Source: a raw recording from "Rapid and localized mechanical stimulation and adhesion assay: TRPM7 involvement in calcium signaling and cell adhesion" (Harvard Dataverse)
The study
The authors vibrate the soft gel beside cultured human umbilical vein endothelial cells (HUVECs) with a glass probe and record calcium. One series varies the gel coating to vary adhesion; another compares TRPM7 siRNA with non-targeting siRNA.

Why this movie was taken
It is one of many single-field recordings in the coating series, not selected for what it shows. The 20 kPa polyacrylamide gel is untreated (no crosslinker or fibronectin; condition read from the file label); no siRNA. Left: DIC. Right: same field, YPet/ECFP ratio of the Cameleon calcium sensor (higher = more calcium), log colour scale: blue <=1.5, cyan 2.0, green 2.7, yellow 3.7, red >=5. Brightness follows sensor fluorescence; colour in dim areas is unreliable. 40x widefield, 37 C, about 0.4 µm per pixel (inferred). 18 unevenly spaced frames at 0, 30, 60, 90, 120, 187, 192, 202, 212, 222, 232, 242, 252, 262, 292, 322, 352, 382 s. The stimulus (about 207 Hz, probe about 6 µm from the cell edge) fell in the unfilmed gap between frames 5 and 6; probe position was not logged. Fluorescence smoothed and background-subtracted; no bleach or drift correction.

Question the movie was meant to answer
Does the calcium ratio in a cell on uncoated gel differ before and after the vibration, and if so where and for how long?

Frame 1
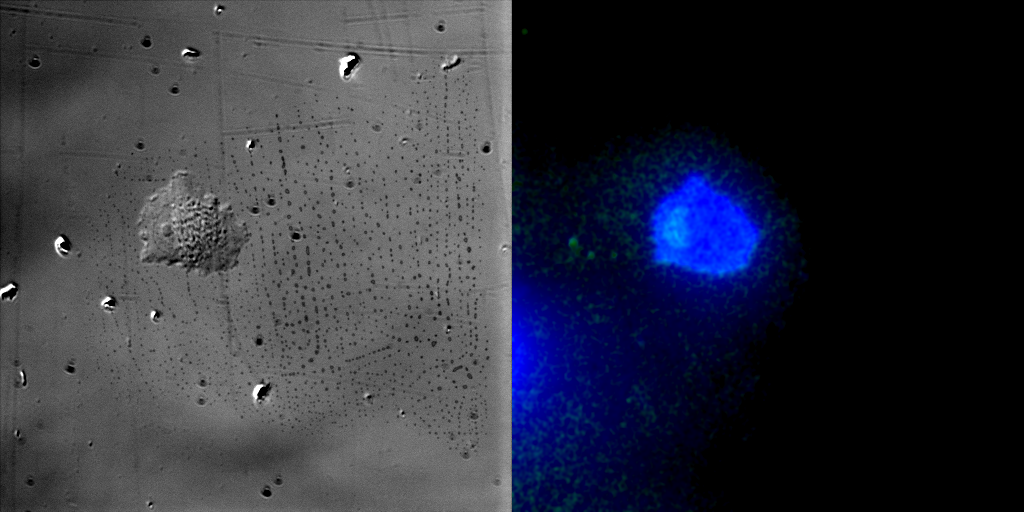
A single human umbilical vein endothelial cell sits isolated on a soft, uncoated polyacrylamide gel. It keeps cytosolic calcium low by pumping the ion out of the cell and into the endoplasmic reticulum, so opening channels in either membrane can raise it quickly. The Cameleon reporter follows this: calcium binding to its calmodulin brings ECFP and YPet closer, raising the ratio. In other work, endothelial cells sense force through integrin adhesions, the actin cortex and mechanosensitive channels, with TRPM7 the candidate in this study. Without fibronectin or crosslinker, this cell probably has few strong integrin anchors, so the experiment asks whether gel vibration can still trigger calcium entry or release.

The cell now appears to be at rest. Its ratio is near the bottom of the scale almost throughout, as expected when pumping balances leak. It has spread only modestly, with an irregular margin, no long protrusions and a granular, organelle-rich centre, consistent with weak adhesion. One side has a slightly higher ratio, over a smoother region that may hold the nucleus; this could be a real calcium difference or a local difference in sensor behaviour or cell thickness. One frame cannot show whether this baseline is steady, and the dim signal outside the cell is not interpretable as calcium.

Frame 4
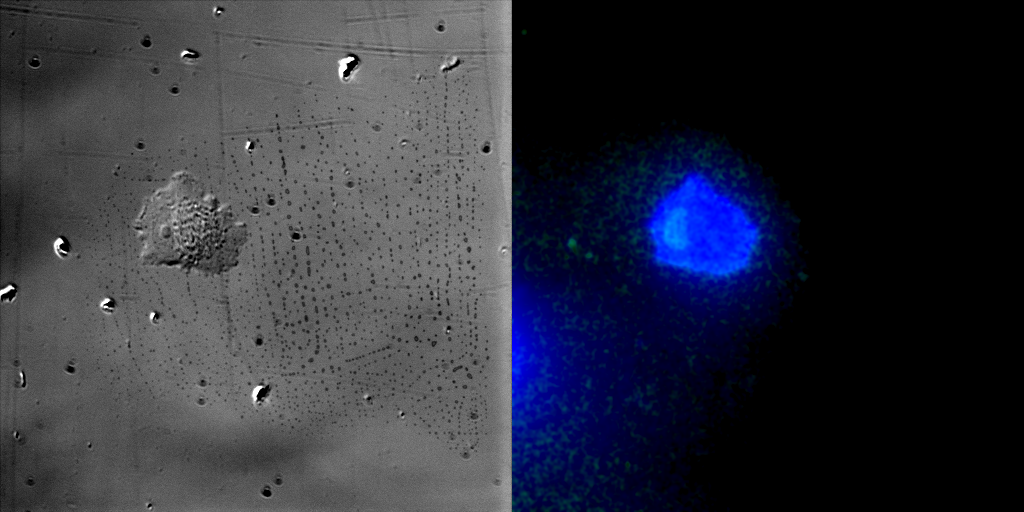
The endothelial cell holds a steady resting calcium level, with extrusion and ER uptake still matching leak. By the recording's schedule this fourth frame is at 90 s rather than 67 s, still before the vibration. The interior Cameleon ratio stays near the bottom of the scale in all four frames, within about 1% of its mean, with no spike or wave, so spontaneous oscillations are absent at this 30 s sampling, though briefer ones could be missed.

The rim is less steady: the ratio is slightly raised along one long margin at 0 and 90 s, but along the opposite margin at 60 s. Calcium entry should not swap edges like this; slight movement between the two sensor exposures probably does it, so edge colour in this cell must be read with care.

The slightly higher patch persists over the smooth region with a small round body in DIC, probably the nucleus and a nucleolus. Its stability favours a standing difference, such as how the sensor behaves in or over the nucleus, over a passing release.

The margin on the nuclear side has crept outward by about half a micrometre and looks more ruffled, suggesting weak actin-driven protrusion. The cell seems alive and able to probe the gel, but gains little area, consistent with limited adhesion.

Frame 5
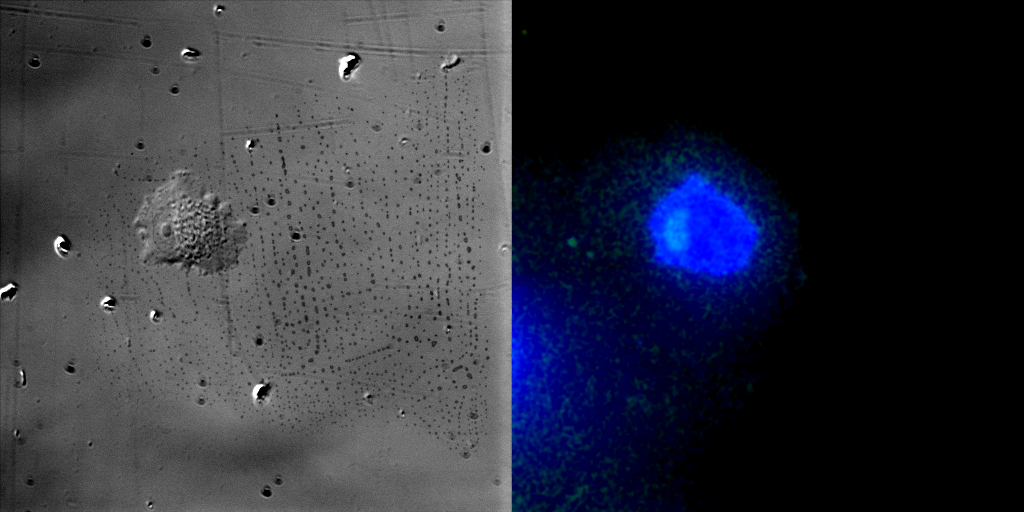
The endothelial cell still holds its resting calcium, so pumps and leak remain balanced. By the recording's schedule this is the fifth frame, at 120 s, the last before the vibration. The interior Cameleon ratio stays near the bottom of the scale, giving five quiet frames over two minutes as the baseline for any later rise. The faint rim has again changed sides, from one long margin at 90 s to the opposite one now, with no change inside the cell.

The slightly higher patch has not spread or moved and still overlies the probable nucleus and nucleolus, further support for a standing difference rather than a calcium release.

The cell surface is active. Small rounded bulges, either ruffles or small blebs, stand out beside the nucleus and on the far side. Along one long margin next to the nucleus, a dark fold visible faintly from the start has lengthened, with only a thin, fringed sheet of cell beyond it. That edge is probably thickened or under tension already, before any stimulus, although the outline there has not yet moved. The cell thus remodels its edge without gaining appreciable area, consistent with weak anchorage, and without a detectable calcium change.

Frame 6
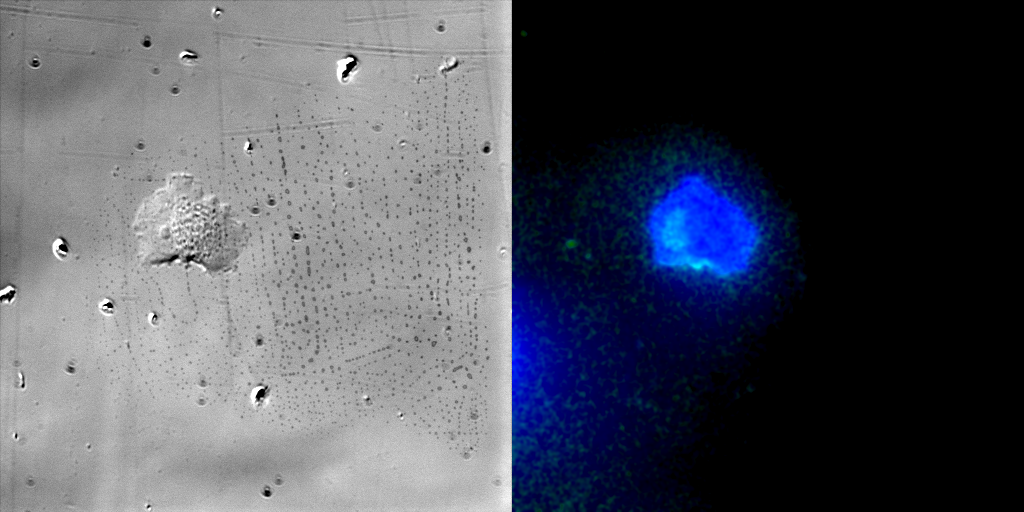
The endothelial cell shows no large calcium response, but it may carry a slight one. By the recording's schedule this sixth frame is at 187 s, the first after the vibration. The Cameleon ratio is about 3% above baseline across the interior, nucleus included, where baseline frames varied by under 1%. That could be the tail or beginning of a small cell-wide rise, or a focus or background offset after the probe was handled. It is far below the 10% change used to call a response in earlier work with this method (PMC3203865).

The ratio also rises toward 2 along a short stretch of one long margin. Before vibration the rim already brightened on one side or the other, so movement between the two sensor exposures could cause this, though this rise is the strongest so far and local entry through stretched channels is not excluded.

The same margin is being remodelled. The fold present before the stimulus is sharper, and the thin fringed sheet beyond it has drawn back by roughly a micrometre, leaving a shallow notch, while the rest of the outline largely holds. Probe or gel motion may have loosened weak attachments there, or actomyosin may be contracting; the unlogged probe position leaves this open.

A larger transient during the gap could have been missed if it was very brief, since imaging resumed soon after the vibration.

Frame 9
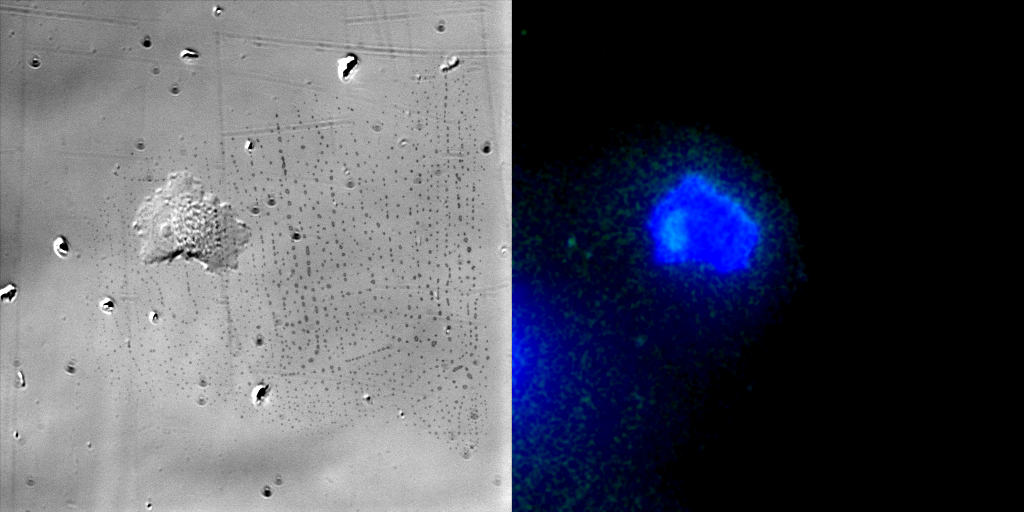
The endothelial cell actively draws in the margin beside the nucleus while any small calcium excess disappears. By the recording's schedule these frames run from 187 to 212 s. The edge withdraws by about 2 µm over these 25 s, allowing for drift of the field, and the notch deepens into a concave arch with a thick ridge, while most of the remaining outline holds. Gel motion alone should displace the edge at once, so a retraction that continues for tens of seconds points to actomyosin contraction, or elastic recoil as weak attachments peel. Vibration may have started it, but the fold was there beforehand.

The interior Cameleon ratio is still about 2% above baseline at 192 s and is back at baseline by 202 s. If this was calcium, it was small, cell-wide and cleared within about 15 s of resumed filming; a passing focus or background change could look the same.

The raised ratio along the retracting edge extends along most of that margin at 192 s, when the opposite edge is low, is nearly gone by 202 s, and gives way at 212 s to a faint rise along the opposite margin. It never spreads inward, and the rim swapped sides in the same way before vibration, so slight movement between the sensor exposures explains it better than calcium entry. A brief submembrane rise remains possible. The nuclear patch persists.

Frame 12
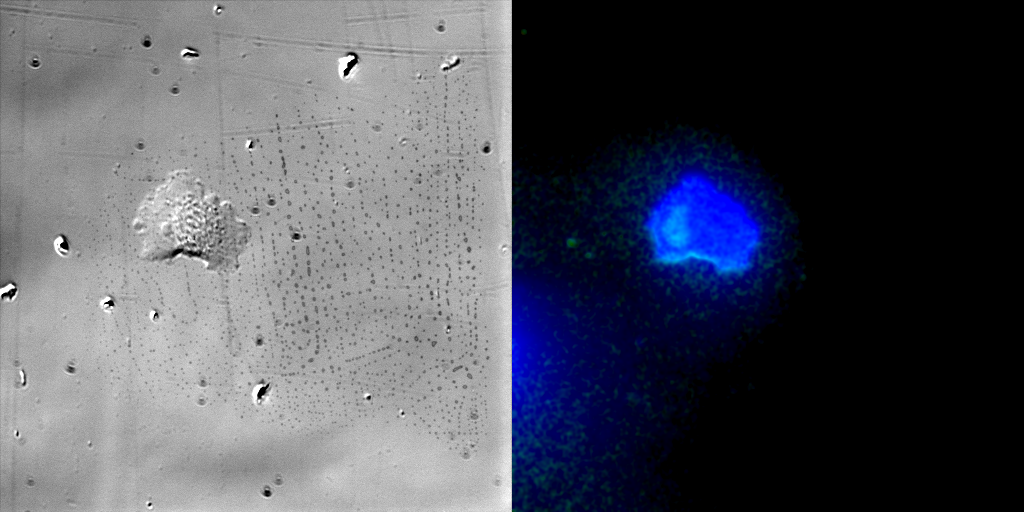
The endothelial cell stays at resting calcium between 212 and 242 s on the recording's schedule, so extrusion and ER uptake still match leak about a minute after filming resumed. Its interior Cameleon ratio remains within about 1% of the pre-vibration level, and the patch over the probable nucleus persists.

In the ratio, mainly the rim changes. It is higher along the margin opposite the notch at 212 and 232 s, stands out on neither side at 222 s, and is clearly higher along the notched margin at 242 s. Calcium entering through channels or a tear should spread inward from a fixed site rather than alternate between opposite edges, so this strengthens the reading of slight movement between the two sensor exposures. The bright rim at 242 s is therefore not good evidence of a late response.

Retraction of the notched edge slows and nears its end: it moves in by a further micrometre or less, and the two ridge segments join into one smooth, continuous arch. The cell margin probably now hangs between the attachments at either end of the arch, where cortical tension bows it inward, and this needs no sustained high calcium.

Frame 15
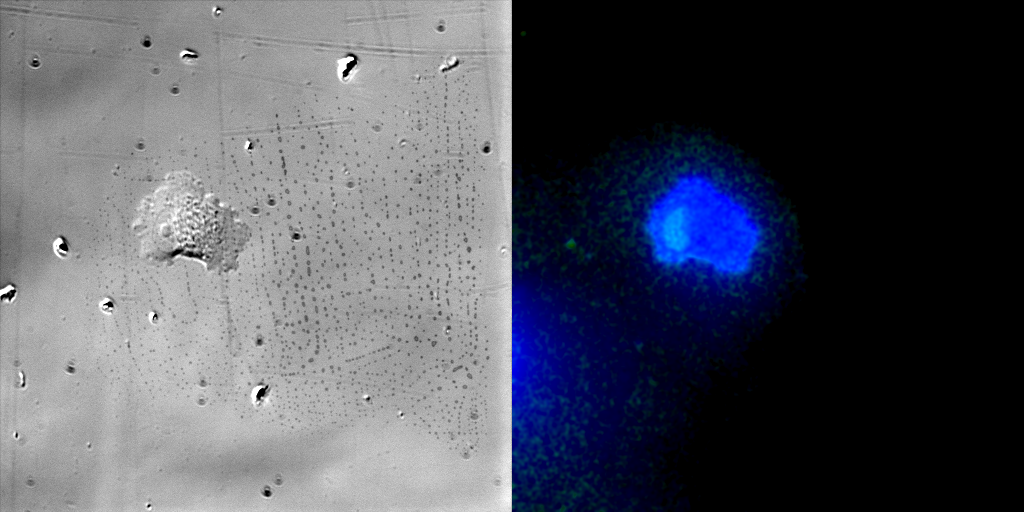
The endothelial cell shows no clear calcium response between 242 and 292 s on the recording's schedule, so pumps and ER uptake apparently still balance leak. The interior Cameleon ratio stays close to the bottom of the scale. It is at baseline at 252 and 262 s and about 2% above it at 292 s. That last rise is uniform, comes more than 100 s after the stimulus and nearly matches the small excess seen when filming resumed, so offsets of this size need not be calcium responses to vibration.

The high rim on the notched margin is gone by 252 s, when the opposite margin is faintly raised; neither edge stands out at 262 s, and the notched one is only faintly higher at 292 s. It fades without any inward wave, again favouring movement between exposures over local entry. The patch over the probable nucleus persists.

The arch and its ridge neither deepen nor refill, so retraction has stopped and the cell has not visibly re-extended this edge. Probably, cortical tension balances the remaining attachments, and the sparse adhesion sites on uncoated gel give new protrusions little to hold.

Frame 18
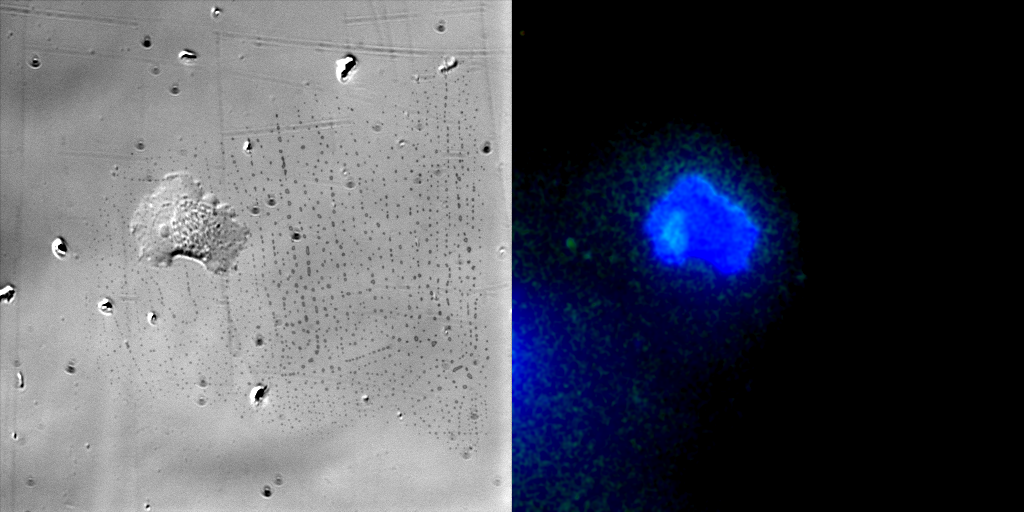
The endothelial cell ends the recording at resting calcium, its pumps and ER uptake still apparently balancing leak. These frames run from 292 to 382 s on the recording's schedule. The interior Cameleon ratio stays within about 2% of its pre-vibration level, and the patch over the probable nucleus persists. The notched margin brightens at 322 s, then fades by 352 s as the opposite margin rises faintly and stays so at 382 s. This repeated swap without inward spread again favours movement between exposures over calcium entry.

The cell's surface remains active. The nuclear side loses its small bulges and looks smoother, but its outline advances no further than the field itself drifts, so the cell is probably resorbing blebs or ruffles there rather than extending a lamella. Rounded bulges persist on the side opposite the notch. The concave arch does not refill, suggesting lasting tension or lost attachments.

The movie therefore shows no convincing calcium response from 187 s onward; the 2 to 3% excess at 187 and 192 s is too small and too close to later fluctuations to count. A very brief transient within the unfilmed gap remains possible, and one cell cannot show that weak adhesion prevented a response.

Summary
An endothelial cell keeps cytosolic calcium low by extruding it and pumping it into the ER, so channels opened by force could raise it quickly. On the recording's schedule, this cell rested quietly from 0 to 120 s. Its interior Cameleon ratio varied by about 1% near the bottom of the scale, while its weakly spread margin ruffled or blebbed and one long edge beside the nucleus already carried a dark fold.

By 187 s, after the unfilmed vibration, that edge had begun to draw back. Most of its retraction was filmed: about 2 µm from 187 to 212 s, slowing to a stop by about 242 s after some 3.5 µm in all, leaving a concave arch that did not refill by 382 s. This gradual course fits actomyosin contraction or peeling of weak attachments better than direct displacement by the gel.

The interior ratio was 2 to 3% above baseline at 187 and 192 s and back by 202 s. Rim rises alternated between the notched and opposite margins throughout, before vibration (60 and 90 s) as well as after it, without spreading inward, which fits movement between sensor exposures better than calcium entry.

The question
The movie answers this largely: there was no large or sustained difference. The interior exceeded its 0–120 s mean by 2.9% at 187 s and 2.4% at 192 s, across cytoplasm and nucleus, then returned. A 2.0% excess recurred at 292 s without a stimulus, and earlier work with this method counts changes within 10% as no response (PMC3203865), so a slight cell-wide rise lasting at most seconds after filming resumed is possible but unproven. The rim rises, strongest at 192 s, changed sides as they did before vibration, so I do not count them, though a brief submembrane rise cannot be excluded.

A large response like that of one fully fibronectin-coated cell in the same dataset, whose ratio went from 1.9 to above 5 and was still about 2.5 nearly a minute after filming resumed, would have been seen; only a very brief transient could hide in the gap. One uncoated cell against one coated cell cannot show that weak adhesion prevented a response.

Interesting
1. The cell retracted one edge over tens of seconds and kept the arch without sustained raised calcium. This could mean peeled attachments, or tension held by Rho kinase and myosin. I am confident of the shape change but not of its cause or its link to vibration, because the fold was there beforehand. Test with logged probe positions, sham trials (probe set and lifted without vibration), traction microscopy and a Rho-kinase inhibitor.

2. As the notch retracted, the edge opposite it and the one farthest from the nucleus moved outward by about a micrometre, while the nuclear side had made most of its small advance before vibration. The cell may be shifting or redistributing protrusion after losing an edge; the change is small, so confidence is low to moderate. Test by imaging labelled actin and membrane in three dimensions, with and without vibration.

3. The ratio over the probable nucleus was about 10% higher than in the cytoplasm before and after vibration. It could reflect different sensor behaviour there, cell thickness or a real nuclear calcium difference. I am confident it persists and fairly confident it overlies the nucleus, but not of its cause. Test with a DNA stain, a calcium-insensitive FRET control and calibration with ionomycin and EGTA.

